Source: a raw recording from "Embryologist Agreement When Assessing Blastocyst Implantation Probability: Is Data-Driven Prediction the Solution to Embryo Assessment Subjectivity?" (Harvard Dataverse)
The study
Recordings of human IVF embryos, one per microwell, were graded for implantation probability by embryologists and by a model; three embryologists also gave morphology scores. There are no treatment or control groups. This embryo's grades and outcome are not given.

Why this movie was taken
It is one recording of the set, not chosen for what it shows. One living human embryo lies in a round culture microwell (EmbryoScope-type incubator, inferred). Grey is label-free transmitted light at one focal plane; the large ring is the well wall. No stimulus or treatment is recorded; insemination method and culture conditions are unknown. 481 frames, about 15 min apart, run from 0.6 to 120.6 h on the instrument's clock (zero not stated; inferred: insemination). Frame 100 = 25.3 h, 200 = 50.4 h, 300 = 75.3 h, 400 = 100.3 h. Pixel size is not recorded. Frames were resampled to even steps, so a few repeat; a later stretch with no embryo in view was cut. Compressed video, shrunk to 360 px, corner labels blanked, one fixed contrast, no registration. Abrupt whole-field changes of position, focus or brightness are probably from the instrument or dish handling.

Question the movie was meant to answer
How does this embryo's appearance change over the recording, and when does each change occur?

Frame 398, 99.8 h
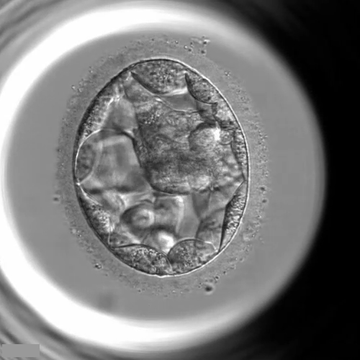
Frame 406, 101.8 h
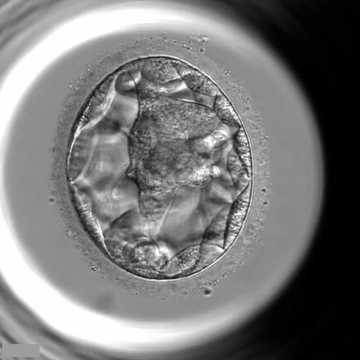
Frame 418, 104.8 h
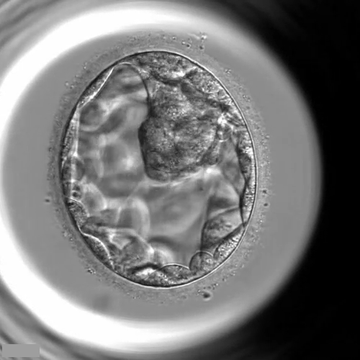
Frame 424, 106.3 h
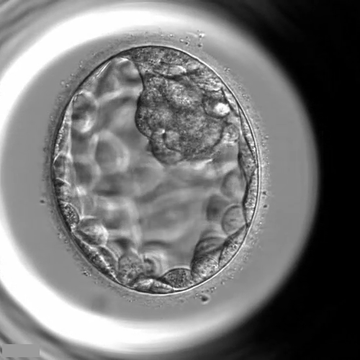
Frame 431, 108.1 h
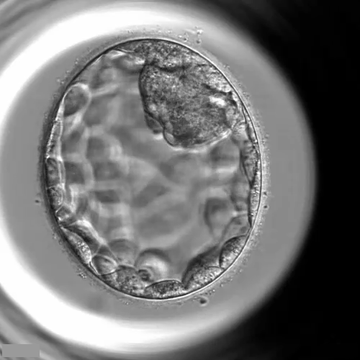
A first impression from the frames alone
Refilling after collapse is several times faster than the first expansion through the same size range. Seen: the first expansion takes about 17 h (99.8 to 116.8 h) to go from roughly 190 to 305 contact-sheet pixels wide. After the collapse the blastocyst goes from roughly 187 to 292 pixels in 3 h (117.6 to 120.6 h). If depth scales with width, the refilling volume rate is roughly five times higher (by-eye estimate). Inference: pump capacity may not have set the pace of the first expansion. Resistance from a thick unstretched zona, the work of stretching the wall, or fewer pumping cells may have done so. Alternatively, solutes retained in the collapsed cavity may draw water in passively. The notes describe each expansion but never compare them. The comparison spans different developmental times, so zona softening and pump maturation are confounded.

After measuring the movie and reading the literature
Collapsed embryo refills faster than it first grew
After its fluid-filled cavity suddenly deflated, this human embryo swelled again several times faster than it had the first time through the same sizes; a second embryo did so about twice as fast, and a third, which deflated at an earlier stage, showed no clear speed-up.

A blastocyst swells because its outer cell layer, the trophectoderm, moves salt and water into the cavity while a stretched wall pushes back. This embryo swelled, deflated within about half an hour and swelled again, so one tissue can be compared with itself.

What cannot be tested here comes first: pressure, ion transport, leak and depth were not measured, so the cause is inferred.

The speed difference is measured. Volume rose from 3.3 to 12.7 Mpx3 between 98.35 and 116.85 h, fell to 3.4 at 117.6 h and regained 11.5 by 120.6 h. At matched volumes refill was about 5.6-7.8 times faster up to 9.5 Mpx3, then 2.6-3.9 times. Averaging over key frames could smooth the first growth, but its fastest 1.5 h (1.17 Mpx3/h, every-frame outline) is below the refill's slowest (2.23). Projection could shrink the ratio: a collapsed embryo twice as deep as assumed leaves 2.95. Resampling and cropping of the movie cannot create it, though the recording ends before the former maximum.

Two of three collapses seen show the speed-up. EJDF_920 refilled about 1.8 times faster (1.33-2.38 at 2 px outline error, reaching 1 at 4 px), with no clear difference near its maximum. TDEI_566 collapsed while its cavity was still small, and by eye shows no clear speed-up. OITB_401 shows no collapse.

What set the first pace? Gradual pump maturation or cell addition is insufficient in the main embryo: filling per surface averaged 4.1 px/h in the last 2.75 h before collapse and 12-19 px/h soon after. Loss of zona contact is insufficient too: EJDF touched a thick, recoiled zona again by frames 450-453 and still filled faster, and the main embryo stayed fast after contact. I favour loss of cavity pressure, which normally opposes inflow or drives leak. EJDF's declining flux fits, although cells rejoining its outline may inflate the first values. The main embryo fits less well: its flux rose from 12 to 19 px/h before falling to 11. Easier re-stretching of a once-stretched zona, retained salts and a possible zona breach remain open. The first reader's point that pump capacity may not have limited first growth is supported for the main embryo; its causes are only narrowed.

The record does not mention this; the paper could not be read. Recovery mostly within 3 h is known in human embryos (PMC11247853), and the punctured zebrafish ear refills 2-5 times faster (PMC6773445). What remains is the matched-volume comparison in two embryos: a new case of a known kind.

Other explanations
1. Pump or cell-number maturation, about 10% as main cause. For: flux rises 2.2 to 4.1 px/h during first expansion. Against: a further 3-4.5-fold jump within about 2 h.
2. Zona: thinning, loss of contact, or a once-stretched shell that re-stretches easily, about 20%. For: the main embryo is free of its zona at first; zona equivalent diameter 290 px before collapse, 239 after (hand, buckled shell); TDEI, whose zona was never much stretched, shows no clear speed-up. Against contact/thinning alone: in EJDF the zona recoils thick and is touched again by about frames 450-453, yet 453-460 is still 1.8 times faster. Easy re-stretching is not excluded and cannot be separated from the best explanation.
3. Retained solutes drawing water, about 15%. A bulk leak loses solute with water, so it needs selective leak or ion storage. Untested.
4. Zona breach or hatching, about 5-10%. Material lies outside the main embryo's zona from about frames 463-469; no breach identified in EJDF.
5. Measurement artefact (focus, rotation, depth), under 5% for the main movie; larger for EJDF, whose interval reaches 1 at 4 px error.
6. First growth slowed by small leaks: brief DP plateaus near 104 and 113 h, but no visible contraction. Small leaks below resolution not excluded.

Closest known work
Nearest: PMC11247853 (opened, passages): human time-lapse collapse study; measures recovery duration, states most embryos re-expand gradually within 3 h, explains collapse as leakage relaxing tension and gaps closing. Same event and refill time. Left as new here: only the comparison with the same embryo's first expansion at matched volume.
Nearest in mechanism: PMC6773445 (opened, passages): punctured zebrafish ear, fluid flux 2-5 times the unpunctured ear, decaying as volume recovers, explained by pressure feedback. Different organ, induced puncture, contralateral control.
PMC6334947 (opened): thawed human blastocysts, expansion rate correlates with trophectoderm cell number; not spontaneous collapse against first growth.
PMC8933899 (opened): human expansion rate from hourly areas; suggests adding collapses in future.
PMC6993169, PMC10546075, PMC11595650, all opened in passages: collapse definition and prognosis, expansion and zona thinning; no matched comparison seen.
Niimura 2003, Marcos 2015, Glass 1973: citations only, not opened.

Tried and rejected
First wide-tolerance DP outline locked onto the outer zona, rejected; tightened DP kept as a check. Width-only comparison replaced by matched volume. An earlier draft said TDEI_566 had no collapse; denser viewing found one. Depth rules applied equally to both phases do not test phase-specific depth, so that was added. The 'ratchet' reading (fast to the old maximum, slow beyond) was dropped: the main movie ends before its old maximum and EJDF had already slowed before collapse. Searches for a matched-volume comparison found none; older papers were not readable.

